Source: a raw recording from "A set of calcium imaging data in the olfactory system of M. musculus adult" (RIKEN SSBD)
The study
Two-photon GCaMP imaging in living adult mice of olfactory sensory neurons and of mitral/tufted cell dendrites in olfactory bulb glomeruli, under controlled nasal airflow. Trials vary airflow rate, odor, dilution, and periodic versus continuous airflow.

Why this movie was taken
It is one trial of a concentration series in a tracheotomized mouse, not chosen for what it shows. Mitral/tufted cells (dendrites in glomeruli, inferred) carry GCaMP3, brighter when calcium rises. The odor is amyl acetate 1:8100 (inferred from the file label). Artificial sniffing runs at one cycle per 0.6 s (inferred). Stimulus times are not recorded; onset near 55 s is inferred from other sampled trials, and offset is not given. Both panels show the same 509 x 24 µm strip, 0.66 µm per pixel. Top: fluorescence, fixed contrast, lightly smoothed. Bottom: dF/F against the 48-53 s mean, blurred 4 µm: black no change, red +30%, yellow +80%, white +150% or more, blue -25%, cyan -50%. There are 207 frames, 0.106 s apart, each the mean of 3 scans, covering 48.0-69.8 s of a 73 s recording. Motion and bleaching are not corrected; strong signals can clip.

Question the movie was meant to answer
Does fluorescence in the strip change around odor presentation, where, when and in which direction, and does it follow the sniff cycle?

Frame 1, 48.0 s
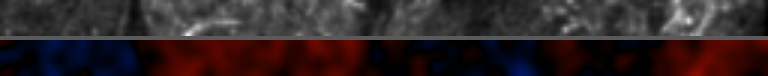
This strip crosses several glomeruli of the olfactory bulb, where sensory axons expressing the same odorant receptor converge and release glutamate onto the apical tufts of mitral and tufted cells. GCaMP3, probably in those tufts, reports calcium entering through NMDA receptors and voltage-gated channels when the cells are excited. Periglomerular and short-axon cells restrain this drive, so an odor can excite some glomeruli and suppress others. Because the mouse breathes through a tracheal tube, nasal airflow is set by the artificial sniff. The trial asks what dilute amyl acetate adds to that airflow-paced activity.

Odor is not expected for about 7 s, yet the tufts are not silent. One stretch of bright, fibrous neuropil, roughly 150 µm long and so perhaps one large glomerulus or two neighbors (the median effective diameter in mice is about 78 µm [PMC12686850]), sits about 8% above its baseline mean, as does a stretch at the far end of the strip. At the opposite end, across a narrow dark gap from the bright stretch, the neuropil is slightly below its mean. Differences that follow neuropil boundaries suggest glomerulus-wide fluctuation, since tufts in a glomerulus share input and are electrically coupled in other work. Airflow alone could drive it, as sensory neurons can respond to mechanical stimulation, or it could be spontaneous bursting; one frame cannot separate these, or exclude slight tissue movement.

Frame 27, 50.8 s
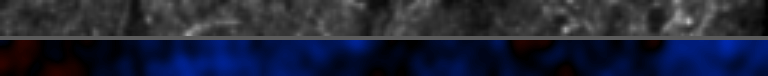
The tufts keep fluctuating well before odor, and whole stretches of neuropil swing together. The large bright glomerular stretch and the neuropil at the far end begin above baseline and then dip below it about every 0.6 s, near 48.3, 49.0, 49.5, 50.1 and again now, recovering fully between dips. These swings stay within about 10 to 13% of the mean, and no sustained rise builds. Such regularity at the inferred sniff period favors airflow-driven excitation over irregular bursting. In rats, nasal airflow without odor likewise imposed a breathing-related rhythm on some mitral/tufted cells, attributed to sensory neurons that respond to air pressure [PMC3027679].

The opposite end, beyond the narrow dark gap, is out of step, brightening at 49.4 s as the far end dims and fading as that end rises. Glomeruli probably have different sniff phases, set by receptor input timing and local inhibition. Fine processes hold their lateral position, but slight focal movement with each sniff could still contribute.

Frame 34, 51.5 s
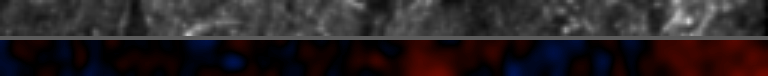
The neuropil completes one more full swing in about 0.6 s, again matching the sniff period, as pacing by airflow predicts. The far end rises first, at 50.9 s, while the large bright glomerular stretch is still below its mean. Both are raised at 51.0 s, the far end most. The far end is lowest by 51.3 s and the bright stretch by 51.4 s, and the far end is rising again now. The neuropil at the opposite end runs late, dimmest around 51.0 s and slightly raised at 51.2-51.4 s. These lags could reflect differences in receptor input timing or inhibition.

The neuropil just past the second dark gap, on the other side of the bright stretch, rises with the far end at 50.9 and 51.5 s. The territories therefore do not share one phase: this neuropil and the far end lead, the bright stretch follows, and the opposite end is nearly in antiphase.

The far end goes from about 5% above to about 11% below its mean within 0.2 s. That is quick but not impossible for the indicator, since GCaMP3 decay times near 0.22-0.25 s have been measured in beating heart cells [PMC4630588]. The whole territory changes in the same direction, as calcium would make it do, although focal movement with each sniff may still contribute.

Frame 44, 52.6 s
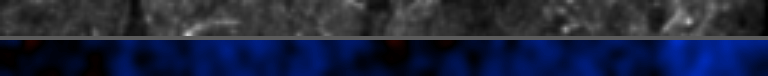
The tufts go through about two more sniff-paced swings, with no sustained rise before odor. The far end is raised at 51.5 s, below its mean by 51.8 s, raised at 52.2 s and below it again by 52.3 s, a spacing close to 0.6 s. The large bright glomerular stretch is up at 51.7 and again at 52.2-52.3 s, outlasting the far end both times. The opposite end is slightly raised at 51.8 s and dimmest near 52.2 s, when the bright stretch is high, so its lag repeats. Consistent order across sniffs suggests glomerulus-specific timing of input and inhibition.

Now nearly all the neuropil is below its mean, the far end most, by about 12%. That depth is ordinary for the far end, which fell as far near 51.9 s, but this trough is more widespread and includes the neuropil next to the far end. Calcium clearing between inhalations could produce it, though such broad dimming also fits a small focal shift. It is not evidence of odor-evoked inhibition, since odor is not expected until about 55 s.

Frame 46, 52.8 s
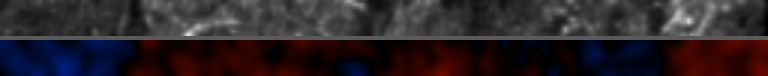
The mitral and tufted tufts enter another excitatory phase about 0.6 s after the last, as expected if each artificial inhalation renews sensory input. The neuropil beyond the dark gap recovers first, already slightly above its mean at 52.7 s while the large bright glomerular stretch is still below. The far end climbs from its deep trough to near baseline, then above it at 52.8 s, when the bright stretch also rises. The opposite end does the reverse, sinking from near baseline as the others brighten, so its late phase repeats. Input arriving later there, or inhibition recruited by earlier-firing glomeruli, could explain this.

The broad trough reversed within 0.2 s, so it was part of the sniff rhythm, not lasting suppression. Opposite changes in neighboring neuropil argue against a strip-wide brightness change, but sniff-locked focal movement can raise some structures and lower others, and the far end's fast rebound keeps that open. No sustained rise precedes odor.

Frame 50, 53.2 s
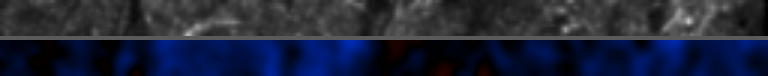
The tufts pass from the excited to the quiet phase of another sniff, with the trough at 53.1-53.2 s, about 0.6 s after the last. Glomerular order largely repeats: the far end fades from 52.9 s and is lowest at 53.1 s, while the large bright stretch peaks near 52.9 s and is lowest now. The opposite end again runs late, still below its mean at 52.9 s and near or slightly above it at 53.1 s. The neuropil beyond the second dark gap is already back near baseline, first to recover as before.

The two halves of the bright stretch differ by only a few percent on this sniff, the half nearer that gap being weaker at 52.9-53.0 s. Across the preceding sniffs the halves rise and fall together with no consistent lag, so the bright stretch behaves as one functional territory, either a single large glomerulus or neighbors with very similar timing.

The fall takes about 0.3 s and stays within about 15% of resting fluorescence, which calcium clearing could achieve, though sniff-locked focal movement may add to it. No odor response is apparent.

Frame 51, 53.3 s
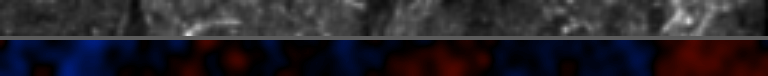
The mitral and tufted tufts begin another excitatory phase, about 0.6 s after the rise at 52.7-52.8 s, as expected if the next artificial inhalation renews sensory input. The far end moves from below its mean to clearly above it in 0.1 s, and the neuropil just beyond the second dark gap is now raised too, while the stretch between them stays slightly low. The large bright stretch has only returned to near baseline, about one sample behind the far end, which is its usual place in the order. The opposite end again sinks as the others brighten.

Fast glutamate-driven calcium entry could produce such a quick onset. The far end brightens throughout its territory, in diffuse neuropil as well as in its bright processes, which favors calcium. A small sniff-locked focal shift could still add to its rebound. The change fits the pre-odor rhythm and gives no sign of an odor response.

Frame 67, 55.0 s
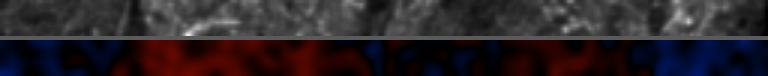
The tufts run through nearly three more sniff-paced cycles, and only the last sample hints at anything new. The large bright stretch peaks at 53.4, 54.0 and 54.7 s, only about 5 to 7% above its mean, and falls below it at 53.7, 54.4 and 54.9 s. All of this is ordinary pre-odor range, so calcium is not held up between sniffs.

At 55.0 s the bright stretch is about 7% above its mean, although one sniff earlier, at 54.4 s, it was about 8% below. The far end is still below its mean, so the usual order, in which the far end leads, is reversed. The neuropil next to the far end is also slightly raised rather than slightly low. An inhalation carrying odor could produce this early rise in two territories, given the inferred onset near 55 s, but one sample of this size could also be sniff variability.

Elsewhere the rhythm continues: the far end and the neuropil beyond the second gap are raised at 53.3 and again at 54.5 s. The opposite end peaks at 54.2 s, about 0.2 s after the bright stretch, so its brief overlap with that stretch at 54.1 s is its usual lag.

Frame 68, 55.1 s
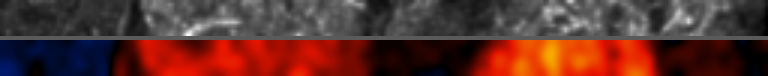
The tufts of two glomerular territories switch on together, almost certainly the first clear odor response. The roughly 120 µm stretch between the neuropil beyond the second dark gap and the far end jumps from barely above its mean at 55.0 s to about +40% on average, near +60% in its core. The large bright stretch climbs from about +7 to about +22% in the same sample. Both are well beyond any earlier swing. Amyl acetate has probably reached sensory neurons whose receptors bind it, and their synchronized glutamate release drives calcium into whole tufts, helped by the tufts' own depolarization.

The stronger rise fills its stretch and stops sharply at both edges, as expected of a glomerulus with one receptor's input. The neuropil just beyond the second gap stays near baseline, and the opposite end stays slightly below its mean, within its usual range, so that is not evidence of inhibition. The far end only recovers to slightly above its mean, as in ordinary sniffs. A focal shift would hardly produce such bounded jumps.

The two territories differ in strength more than in onset, which fits receptors of different sensitivity, or different local inhibition, receiving the same odor pulse.

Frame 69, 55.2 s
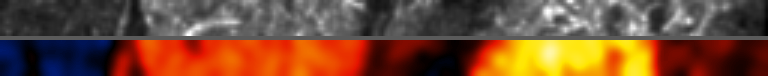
The odor-driven tufts are still loading with calcium, and two glomerular territories now respond together at different strengths. The more strongly recruited glomerulus climbs from about +40 to about +75% across its width, above +100% in its core. The large bright stretch reaches about +40%, several times its largest pre-odor swing, so it too is responding to odor. It began in the same sample yet remains weaker, perhaps because its receptor binds amyl acetate less well or local inhibition limits it; different resting brightness could also affect dF/F.

The bright stretch rises almost evenly along its length right up to both dark gaps, as expected if one receptor's axons feed all of it.

The neuropil just beyond the second gap begins a weak rise, to a little over +10% in its brighter part, while the dim wedge beside it stays near baseline. The far end is only slightly raised, and the opposite end stays slightly below its mean, so excitation remains selective. Whether it follows the sniff cannot yet be judged.

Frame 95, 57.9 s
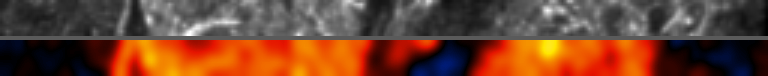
The odor response builds over two inhalations and then declines slowly, with each sniff riding on top. The first strongly recruited glomerulus peaks at 55.3 s and higher at 55.7 s, averaging just over +100% and about +140% in its core. The large bright stretch peaks only about 0.1 s later, near +87% at 55.8 s. A third tuft territory, just beyond the second dark gap, gains less than +20% on the first inhalation but about +87% by 55.8 s, on the second. Its late recruitment fits a less sensitive or slower input that needs repeated odor sampling. Even the far end is briefly lifted to about +20% at 55.8 and 56.3 s, twice its usual peak.

The dim wedge beside the third territory does the reverse. From 55.3-55.6 s it no longer brightens with the sniff, and by 57 s it holds near -10%, about the level of its earlier troughs. Lateral inhibition could do this, but simultaneous glutamate imaging in other mice found suppressed mitral/tufted calcium nearly always accompanied by reduced glutamate input [PMC8059884], so lost sensory drive is at least as likely.

By 57.9 s the three responders have fallen to about +45, +46 and +24%, from about +70% at the same sniff phase at 56.1 s. Receptor adaptation or inhibition could explain this. Peaks still recur every 0.6 s on calcium that stays elevated throughout, so the response follows the sniff.

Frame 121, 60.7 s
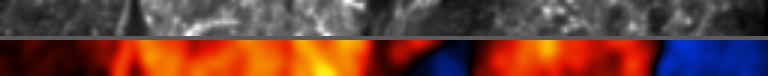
The odor-excited glomeruli hold calcium well above baseline while their sniff peaks slowly decline. The large bright stretch peaks near +60% at 58.3 and 58.8 s, then near +53% at 60.1 and 60.6 s, with troughs near +35% at 59.8 and +33% at 60.3 s. Each inhalation therefore still renews excitation on top of a sustained response.

The first strongly recruited glomerulus loses more: at similar sniff phases, 58.9 s and now, it goes from about +46 to +32%, while the bright stretch falls only from about +57 to +49%. The third territory fades fastest, to about +20%. Stronger adaptation or inhibition could explain these differences, and both adapting and sustained glutamate input occur among glomeruli in other work [PMC8059884].

The far end sinks gradually, swinging around a mean that passes below baseline near 58 s and reaches about -12% now; its troughs are about -17% at 60.2-60.3 s, between rebounds to about -6%. It was near baseline at a similar phase at 57.9 s, so sniff phase alone cannot explain this. Reduced sensory drive or lateral inhibition of tonic, airflow-driven activity is plausible, but focal drift or bleaching could contribute. The dim wedge stays near -10% with almost no sniff swing, as if its airflow-driven excitation were switched off.

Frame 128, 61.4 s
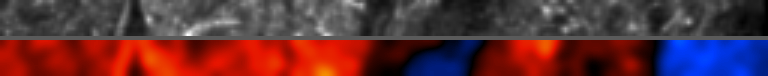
The odor-excited tufts complete about one sniff cycle on top of sustained calcium, as expected if each artificial inhalation delivers a fresh pulse of odor. The first strongly recruited glomerulus is weakest at 60.8 s, peaks at 61.1 s near +37%, about +65% in its core, then falls to about +15%, the core near +30%. The large bright stretch follows about 0.1 s later, lowest at 60.9 s, 0.6 s after its 60.3 s dip, and highest at 61.2 s, near +50%. Its rebound at 60.7 s was therefore probably mainly sniff phase.

The far end still follows airflow, rising from about -20% at 60.8 s to -7% at 61.1 s and sinking to -21% again, so its lowered calcium is not complete loss of sensory drive; inhibition or drift could lower it. Sniff-locked focal movement may enlarge these swings.

The opposite end again runs late, lowest at 61.0 s, then about +20% at 61.3-61.4 s. That is twice its level one sniff earlier, so delayed odor input or release from inhibition is possible, but one cycle cannot establish it. The dim wedge stays suppressed throughout.

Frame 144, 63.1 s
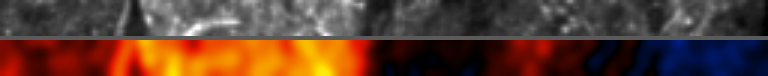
The odor-driven pattern changes within about one sniff, and the excited glomeruli part ways. The first strongly recruited glomerulus loses most of what remained of its tuft calcium: comparing 61.4 with 62.6 s, about two sniffs apart, it goes from about +15 to +5%, its core from about +30 to +15%. The third territory is back at baseline by 61.6 s. The large bright stretch does the opposite. After its lowest trough, about +25% at 61.5-61.6 s, its sniff peaks grow to about +54, +61 and +64% by 63.0 s. Odor may be ending, leaving the bright stretch to lingering odor on a more sensitive receptor, or to release from inhibition by the glomeruli that fell silent.

Suppression lifts at the same moment. The dim wedge rises from about -11% at 61.4 s to near baseline at 61.6 s and swings with the sniff again, above its mean by 62.3 s. The far end jumps from -21 to +3% between 61.4 and 61.6 s, and its troughs become shallower, about -15 to -12%. Returning sensory drive or reduced lateral inhibition fits both and makes bleaching unlikely as their main cause, although focal drift could still contribute.

The far end and opposite end keep swinging in opposite directions at the sniff period, so airflow still paces them. The opposite end's peaks slip from about +20 to +15%, so no growing delayed response is evident.

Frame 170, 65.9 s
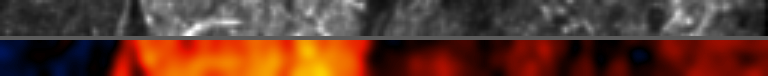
The large bright stretch keeps receiving sniff-paced excitation while activity elsewhere settles toward its pre-odor rhythm. Its tufts peak every 0.6 s, strongest at 63.6 and 64.2 s, about +65%, and easing to about +57% by 65.4 s. Its sniff troughs go from about +37% at 64.0 s to about +30% at 65.7 s, so the decline is slow. GCaMP3 decay alone should not last this long; lingering odor or slow tuft depolarization probably sustains it.

The first strongly recruited glomerulus has only a small, sniff-modulated residue, with its core falling from about +30% at 64.1 s to roughly +15% at 65.9 s.

The far end now peaks above its mean, at about +13% at 63.6, 64.1 and 65.9 s, instead of near -7% as at 61.1 s. These peaks are close to its pre-odor ones, so it has regained its ordinary airflow rhythm. This fits returning sensory drive or release from inhibition and argues against bleaching, though reversible focal movement remains possible. The dim wedge also swings fully again, now mostly above its mean. The opposite end still counters the far end, and its raised level subsides, from peaks near +14% at 63.8 s to slightly below its mean at 65.9 s.

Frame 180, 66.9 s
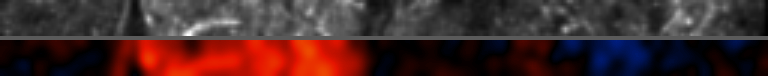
The large bright stretch still receives a pulse of excitation with each artificial sniff, riding on a calcium level that never returns to baseline. Its tufts average about +57 and +53% at 66.0 and 66.6 s and fall to about +26% at 66.3 s, so the peaks are one sniff apart. At 66.9 s they are near +27%, the same as in the preceding trough, so this is the low phase of the sniff and not the end of the response.

The far end leads this rhythm: it is lowest at 66.2 s and above its mean at 66.4 s, before the bright stretch peaks. The opposite end remains out of phase, above its mean at 66.2 s and below it at 66.4 s.

The first strongly recruited glomerulus keeps only a weak residue in its core. Its part bordering the far end dips to about -6% at 66.9 s, and more weakly at 66.1-66.2 s. Both lie within its pre-odor range, so this is probably sniff-paced rather than renewed lasting inhibition.

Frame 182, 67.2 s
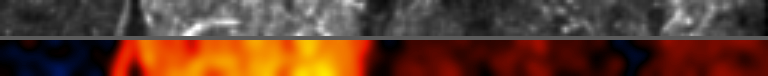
The large bright stretch receives another pulse of excitation, so its low point at 66.9 s was a sniff trough rather than the end of the response. Its tufts climb from about +27 to about +54% by 67.2 s, one sniff after the 66.6 s peak and about as high. Calcium rises over all of it, slightly more within the half nearer the second dark gap, possibly where active tufts are densest. Excitation is therefore still renewed each sniff, consistent with lingering odor, though airflow acting on depolarized tufts could contribute.

The far end again leads, reaching about +14% by 67.0 s and then holding while the bright stretch keeps climbing; the opposite end sinks slightly below its mean. The neuropil bordering the far end recovers from its shallow dip to near or above baseline, confirming that the dip was transient. The first strongly recruited glomerulus rises only weakly, to about +7%, little more than ordinary airflow-paced activity. Sniff-locked focal movement may add to these small swings, but hardly explains the bright stretch's bounded rise.

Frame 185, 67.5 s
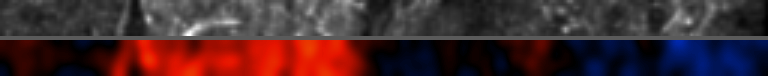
The tufts swing from the excited to the quiet phase of the sniff, as glutamate input from the sensory axons wanes and calcium clears between inhalations. The large bright stretch falls from about +54 to about +26%, most of it after 67.3 s. This matches its 66.9 s trough one sniff earlier, so its sustained calcium has not measurably declined over that one cycle.

The far end again leads, fading by 67.3 s, crossing below its mean at 67.4 s and reaching about -8% now. The opposite end counters it, going from slightly below to slightly above its mean. In the first strongly recruited glomerulus, most tufts return to near baseline, leaving only the weak core residue.

Calcium clearance could explain the bright stretch's fall and much of the far end's, since both lose about 20 to 30% of resting fluorescence in about 0.3 s; sniff-locked focal movement may add to either.

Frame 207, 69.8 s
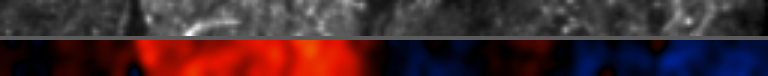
The large bright stretch keeps receiving excitation from each artificial sniff through the end of the movie, on calcium that never returns to baseline. Its tufts peak near +50% at 67.8 s and +46% at 69.6 s, three sniffs apart, and its troughs go from about +26% at 67.5 s to about +21% at 68.1-69.3 s. The response is therefore waning, but slowly, and it was about +65% at its peaks near 64 s. Lingering odor, or slow tuft depolarization topped up by airflow, probably sustains it almost 15 s after it began; without the offset time these remain inseparable.

The far end repeats its earlier phase, rising by 68.2 and 69.4 s while the bright stretch is still near its trough, peaking about 0.1 s before it, and about -8% at 68.6 s and now. Sniff-locked focal movement may enlarge this swing. The opposite end's opposition is looser: it falls below its mean at 68.2-68.3 s but only slightly at 69.5 s. The first strongly recruited glomerulus is back within its airflow-paced range apart from a faint core residue, so persistence is specific to one territory.

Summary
Each glomerulus gathers sensory axons sharing one odorant receptor, whose glutamate drives calcium into mitral and tufted cell tufts, while local interneurons restrain them. From 48 to 54.9 s the tufts swung by about 5 to 13% every 0.6 s, with different glomerular territories peaking at different phases. Artificial airflow probably paced this rhythm.

At 55.0-55.1 s two territories switched on together: the large bright stretch, peaking near +87% at 55.8 s, and a neighboring glomerulus, averaging just over +100% at 55.7 s. A third territory, beyond the second dark gap, reached about +87% only on the second inhalation. The dim wedge beside it lost its sniff swing and held near -10%, and the far end, after a brief rise to about +20%, sank below its mean from about 58 s. Within about one sniff near 61.6 s the wedge and far end recovered as the second glomerulus lost most of its remaining response. The bright stretch then strengthened to peaks near +65% around 63-64 s and waned slowly, still swinging between about +20 and +46% at the end.

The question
Partly answered. Fluorescence clearly changes near the inferred odor onset: the bright stretch is slightly below its mean at 54.9 s, whereas at 55.2 s two bounded territories are excited, at about +40 and +75%. By 65.9 s the response persists mainly in the bright stretch, which remains raised at 69.8 s. Decreases are smaller and less certain: about -10% in the wedge (55.6-61.5 s) and troughs to about -20% in the far end (58-61.5 s). Signals follow a 0.60 s cycle before odor, during the response and to the end of the movie. The tissue hardly moves sideways (within about 0.2 µm), but focal movement cannot be measured and could contribute to the rhythm. Without stimulus or airflow records, odor offset and true sniff phase remain unknown; the switch near 61.6 s may mark offset. A single trial cannot show concentration dependence.

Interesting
1. One glomerulus responds strongly but declines to a small residue by 62-63 s, while the bright stretch, starting in the same sample, stays excited for almost 15 s and even strengthens after 61.6 s. Receptor affinity, adaptation or inhibition could differ. The divergence is clear, its cause is not. Imaging axon terminals and tufts together, with odor timing recorded and GABA receptors blocked, would separate sensory from local causes.

2. The far end leads the bright stretch by about 0.05-0.1 s, and the opposite end lags it by about 0.2 s, before and during odor. This could mean glomerulus-specific timing of airflow-driven input or inhibition. I am confident in the order, less so in a neural origin. Changing sniff rate, stopping airflow and co-imaging a calcium-insensitive marker would test pacing and movement.

3. The wedge loses its sniff rhythm during excitation and regains it, together with the far end, as the second glomerulus weakens. Lateral inhibition released with its source is one explanation. Reduced sensory drive is another, since suppressed mitral/tufted calcium usually comes with reduced glutamate input in other work [PMC8059884]. I am fairly confident in the change, not in its cause, and focal drift could contribute. Glutamate imaging in the same tufts, motion tracking, and silencing of short-axon or periglomerular cells would test it.

